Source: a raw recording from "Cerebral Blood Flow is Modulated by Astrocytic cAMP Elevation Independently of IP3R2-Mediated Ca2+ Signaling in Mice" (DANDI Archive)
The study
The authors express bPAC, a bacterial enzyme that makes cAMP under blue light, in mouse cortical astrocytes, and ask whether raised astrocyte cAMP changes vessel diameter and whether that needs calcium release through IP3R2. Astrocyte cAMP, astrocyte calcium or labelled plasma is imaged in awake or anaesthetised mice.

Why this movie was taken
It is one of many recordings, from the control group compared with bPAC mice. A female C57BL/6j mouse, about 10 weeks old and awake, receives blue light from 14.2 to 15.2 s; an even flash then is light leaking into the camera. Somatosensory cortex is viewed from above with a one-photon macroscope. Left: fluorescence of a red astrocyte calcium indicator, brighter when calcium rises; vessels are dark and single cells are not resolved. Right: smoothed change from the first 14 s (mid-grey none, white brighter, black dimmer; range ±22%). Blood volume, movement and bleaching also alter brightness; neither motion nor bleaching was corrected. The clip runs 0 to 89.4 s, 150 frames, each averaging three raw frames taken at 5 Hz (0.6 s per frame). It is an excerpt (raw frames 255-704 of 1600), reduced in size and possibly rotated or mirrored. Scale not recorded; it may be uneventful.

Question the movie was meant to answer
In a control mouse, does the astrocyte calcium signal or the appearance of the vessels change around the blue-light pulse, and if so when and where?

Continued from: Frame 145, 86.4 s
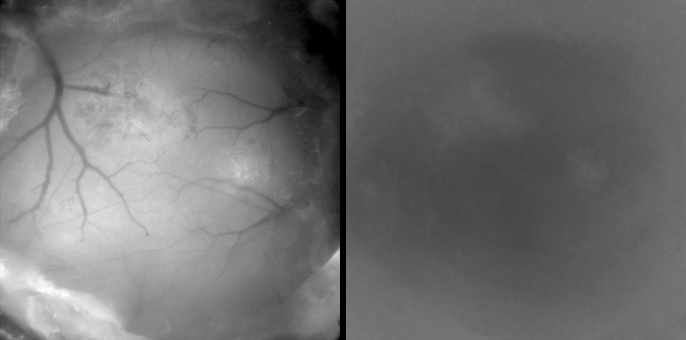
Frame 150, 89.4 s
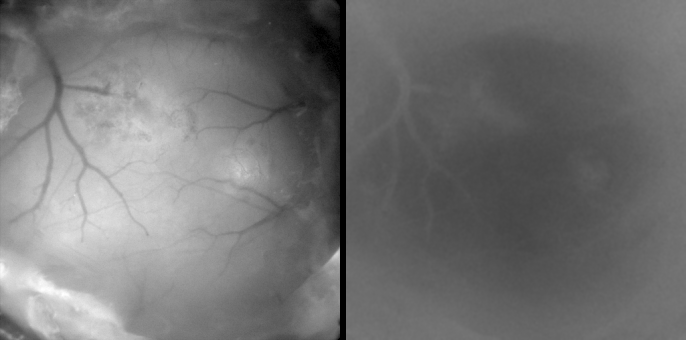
Pial vessels of the large tree probably lose absorbing blood once more while astrocytes stay in their low-calcium phase. The tree is nearly blended in at 86.4 s, faintly light at 87.0 s and clear by 87.6 s; its trunk then strengthens most, through 89.4 s, and looks a few percent narrower. Central tissue holds near -10% and recovers only to about -9%, so here the vessels lighten rather than simply dimming less than tissue. Constriction or emptying is likely, because branches in several directions lighten together while the brain shows no matching shift. The darkest margin jumps by about 3% over the last two frames and tissue beside the trunk gains 2 to 3%, much as when the fourth rise began, so a fifth rise may be starting as the clip ends.

Over the clip, the astrocytes show no clear response to blue light. Their large calcium rises begin before the pulse or long after it, and vessel contrast also swings beforehand, which fits spontaneous, probably arousal-linked activity. One pulse cannot exclude a small effect, and the lower final level may include bleaching.

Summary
Astrocytes tile this awake mouse's cortex. In other work, noradrenaline released during arousal makes them release stored calcium through IP3R2, often across wide areas at once. Here the indicator's pooled glow probably reports such events, mixed with changes in absorbing blood. The signal rises nearly synchronously in two steps from about 4.2 s, averages near +10% at 9.0 s and falls to about -4% by 13.8 s. Blue light leaks into the camera around 14.4-15.0 s. A smaller rise reaches about +1% at 21.6 s, and a low phase then lasts until about 61 s. The strongest event, again two-stepped, peaks at roughly +16 to 18% at 69.0-69.6 s and undershoots to about -8% by 75.0 s. A weak, uneven rise around the large tree's trunk ends after 82.8 s. Each rise begins as the large pial tree lightens against its tissue and its trunk looks about 2-6% narrower; the tree later darkens without widening beyond its starting size. The brain hardly shifts sideways. Bleaching may contribute to the final low level: in this mouse's anaesthetised recording the signal slides about 7% over the same span.

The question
The movie answers partly: I see no response of astrocyte calcium or vessels that can be tied to the pulse. The tissue is near -4% at 13.8 s and again at 15.6 s; the step between them is light leak. A bPAC mouse in the same dataset, by contrast, gains about 25% by 15.6 s. The small rise peaking at 21.6 s follows the pulse by several seconds, but a larger one precedes it, and the largest begins about 47 s afterwards. Other awake control recordings rise at different delays, with peaks at 18, 27 or 37 s, and so give no fixed latency. The large tree is already lighter than its tissue at 13.8 s, and similar contrast recurs long afterwards, as at 49.8 and 89.4 s. Blue light alone can dilate arterioles in other work (PMC5290324), but no darkening or widening follows the pulse directly. One pulse, landing on a falling signal, cannot exclude a small or delayed effect, and at this scale only the largest vessel's width can be followed.

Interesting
1. The large tree lightens at the start of every rise, including each of the two larger steps, blends in near the peak and darkens during the fall (71.4 s). The darkest margin brightens with it or just before it. This could be a large vein or overlying vessels emptying early in arousal and then refilling, as draining veins do at the onset of running (PMC11931294). The order is fairly certain, and a second awake recording of this mouse repeats it; the vessel type and arousal are guesses. The opposite trees mostly mirror the tissue, as if they share less of its signal. Labelled-plasma diameter imaging, haemoglobin imaging and pupil and body tracking would test it.

2. The two largest rises each have two steps, and the weak fourth follows the strongest by about 13 s. Repeated arousal, then partly depleted stores or desensitised receptors, could explain this; confidence is low. Paired locus coeruleus stimulation at varied intervals, with noradrenaline imaging, would test it.

3. The two patches have more weakly changing cores, and at 71.4 s brighter rims that fall slightly late. Scarred or autofluorescent material, perhaps at virus injection sites, ringed by reactive or strongly expressing astrocytes is possible. The pattern is clear, the identity a guess. Two-photon imaging and GFAP and collagen histology would test it.

